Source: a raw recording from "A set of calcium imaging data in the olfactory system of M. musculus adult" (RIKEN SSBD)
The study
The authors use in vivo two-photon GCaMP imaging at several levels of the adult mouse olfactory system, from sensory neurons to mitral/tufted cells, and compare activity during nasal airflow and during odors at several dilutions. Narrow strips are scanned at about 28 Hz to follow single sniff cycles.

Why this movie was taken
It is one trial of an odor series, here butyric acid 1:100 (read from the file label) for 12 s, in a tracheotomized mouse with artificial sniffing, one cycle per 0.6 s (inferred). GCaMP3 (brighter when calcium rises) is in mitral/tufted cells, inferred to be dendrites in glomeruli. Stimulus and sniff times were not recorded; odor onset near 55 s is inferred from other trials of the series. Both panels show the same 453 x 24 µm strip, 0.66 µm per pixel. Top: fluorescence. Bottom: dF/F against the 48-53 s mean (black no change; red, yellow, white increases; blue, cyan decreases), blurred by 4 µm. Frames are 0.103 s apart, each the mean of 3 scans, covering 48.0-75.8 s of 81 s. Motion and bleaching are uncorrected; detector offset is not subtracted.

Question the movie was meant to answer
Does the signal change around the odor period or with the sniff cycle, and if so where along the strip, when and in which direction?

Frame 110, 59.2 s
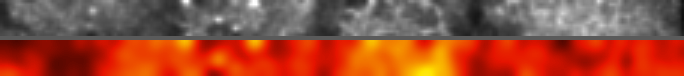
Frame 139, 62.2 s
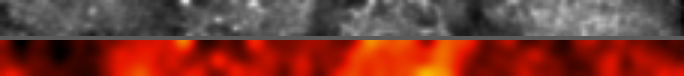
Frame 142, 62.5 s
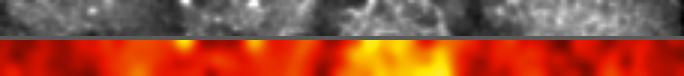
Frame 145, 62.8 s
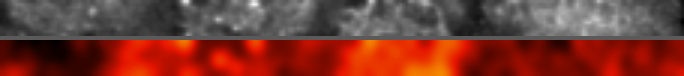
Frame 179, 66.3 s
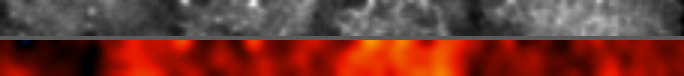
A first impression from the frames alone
One small element in three has a delayed odor maximum and then an off-response while its own tuft goes dark. Frames: at 55.9-58.3 s the strongest dF/F in three lies in the part facing two, opposite this spot. From about 59.1 to 61.4 s the maximum sits at this spot, then the two sides even out. After odor the spot gains again, from about 19% at 68.0 s to 33% at 68.4 s, while the tuft around it falls below baseline. Thin bright lines appear there in the fluorescence and fade by about 73 s. The spot is clearly stronger at 71.0 than at 71.1 s, as airflow calcium falls elsewhere, so it may still follow sniffs that its tuft has lost. Knowledge: GCaMP3 decays in a fraction of a second, so several seconds of signal need continuing calcium or input. Inference: one mitral, tufted or external tufted dendrite with its own late and rebound firing inside a shared glomerulus, perhaps released from inhibition at odor end. The notes mention only the post-odor part and do not link it to the earlier maximum at the same place. A local axial shift bringing another fibre into the plane is the main alternative.

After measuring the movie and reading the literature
One fibre fires again after the smell ends
In one smell-processing knot of the mouse brain, a thin fibre stays bright later into the odor than its surroundings and brightens again just after the odor stops, while the rest of the knot falls below its resting level; this was seen in all four trials opened, strongly in three and weakly in one.

No test here could identify the cell, trace it to a soma or rule out a change of focus, because no z-stack or no-odor trial exists among these movies. The reader's suggestion that the fibre still follows sniffs came out negative, and its late odor maximum is only partly borne out.

Mitral and tufted cells sharing a glomerulus receive the same kind of sensory input but need not fire alike. At the lower edge of glomerulus three lies a thin arc of fluorescence. All of the glomerulus brightens when butyric acid arrives, the arc included. The tuft then adapts, from 154 to 118, while in trial 10 the arc climbs from 104 to 141. In the other trials the raw change is +7%, +4% and -8%. What holds in 4 of 4 trials is relative: pixels picked only for their post-odor signal keep more of their early odor signal than any of about 2,000 segments elsewhere in the strip.

At odor end the tuft halves at about 67.6 s and then goes 15-30% below baseline, some of which may be bleaching. In the three trials that contain the fibre well, it rises again about half a second later and lasts 3-4 s. Peak dF/F is 1.36, 0.34, 1.82 and 2.03 in trials 7 to 10. The weak trial 8 has tissue two rows lower, which probably carries the fibre out of view.

Could processing make this? The display blur enlarges the spot but the arc remains in native pixels. Averaging 3 scans hides faster detail and cannot create a rise lasting seconds. The 24 um strip does truncate the fibre, and its footprint differs between trials 7 and 10. Registration with the fibre masked out finds at most 0.125 pixel row shift between off and post periods, and recovers a known 0.5-pixel shift. Texture correlation is slightly lower between those periods than within the post period, so a small focus change remains possible. My scatter subtraction depends on the fit window, so I do not claim an absent initial response; the off-response survives every fit.

The fibre is not unique: a spot in glomerulus two also gains after odor, weakly in trial 7.

Mitral identity is inferred from PMC4219419, where mitral cells had late maxima and occasional off-responses and external tufted cells had none. Off cells are also known around glomeruli (PMC3578271). Release from inhibition is untested. The source paper was not found. This is a new case of a known kind; what I did not find in print is the contrast between one fibre and its darkening tuft. A z-stack and odors of varied length would settle it.

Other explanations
1. Focus shift bringing another fibre into plane, about 6%. No z-stack, so not excluded. Against: with fibre and spot columns masked out, the off period matches the post period with 0 to 0.125 pixel row shift in 4 of 4 trials and correlation 0.96-0.97; a known 0.5-pixel shift was recovered exactly. For: adjacent post halves correlate better (0.988-0.990), and off versus pre correlates only 0.88-0.91 with shifts up to 0.25 pixel; calcium changes can also lower both. In T10 and T9 frame-scale fibre and spot traces share some fluctuation (0.45, 0.25; T7 -0.15, T8 0.01).

2. Lateral shift at the strip border. T9's fibre sits on the last row and its odor windows register 0.5 row differently against T10; own-trial shifts are small. It could alter T9 and T8 amplitude but not the T10 peak at row 10. About 2%.

3. Late maximum only relative, because the tuft adapts: 35%. Changing the scatter fit leaves a mid-odor excess of 39-47 in T10 and 35-38 in T9, but only 8-11 in T7; early residuals become negative (to -52), so the linear scatter model is imperfect. The off excess survives every fit (46-78 in T7, T9, T10; 17-25 in T8).

4. Passing process of a cell tied to another glomerulus, external tufted or interneuron process: 30%.

5. Vessel dilation moving the fibre: 2%; does not explain the second steep rise.

6. Slow indicator decay, below 2%; residual odor, below 5%: the signal rises after a trough while tuft and glomerulus four are below baseline.

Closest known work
PMC4219419 (opened in passages), the nearest: in vivo two-photon imaging with 15 s odors. Same: delayed maxima and occasional off-responses in mitral cells. Differs: cell bodies, not a fibre beside its own glomerular tuft; none in almost 1000 external-tufted pairs.

PMC3578271 (opened in passages): juxtaglomerular OFF cells (3%) and OFF glomerular regions (2%), shown to follow odor end by varying duration. Differs: synthetic dyes, other cells, no late odor component linked to the off-response.

PMC5890244 (opened in passages): sister mitral/tufted cells of one glomerulus differ in response. Differs: first sniff only.

PMC6175855 (opened in passages): some mitral signals outlast light stimulation of one glomerulus while neuropil follows it; no second rise in the passages read.

PMC8059884 (opened in passages): diverse slow glutamate signals onto mitral/tufted dendrites, by glomerulus.

PMC3610170 (opened in passages): apparent off-responses from sniff bursts in awake mice; would not apply if sniffing is artificial, as inferred.

Left as new: the direct contrast within one glomerular outline between a fibre with a late odor signal plus off-response and a tuft below baseline.

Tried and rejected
Sniff-following after odor: not detected. Late hump as a robust raw rise in every trial: rejected, 3 of 4 and clear only in T10; row-based ROIs give a rise in only 2 of 4 (T10 110 to 133, T9 123 to 131; T7 120 to 117, T8 115 to 101). Only one element has an off-response: rejected. "About zero fibre response at odor onset": dropped, it depended on the fit window. Lateral shift: at most 0.125 pixel rows between off and post. x 200-206 trace drifts and was not interpreted.

Correction to my first draft: the texture correlations quoted there mixed two references; a check replaces them, and the T7-T9 trial strengths were misworded.

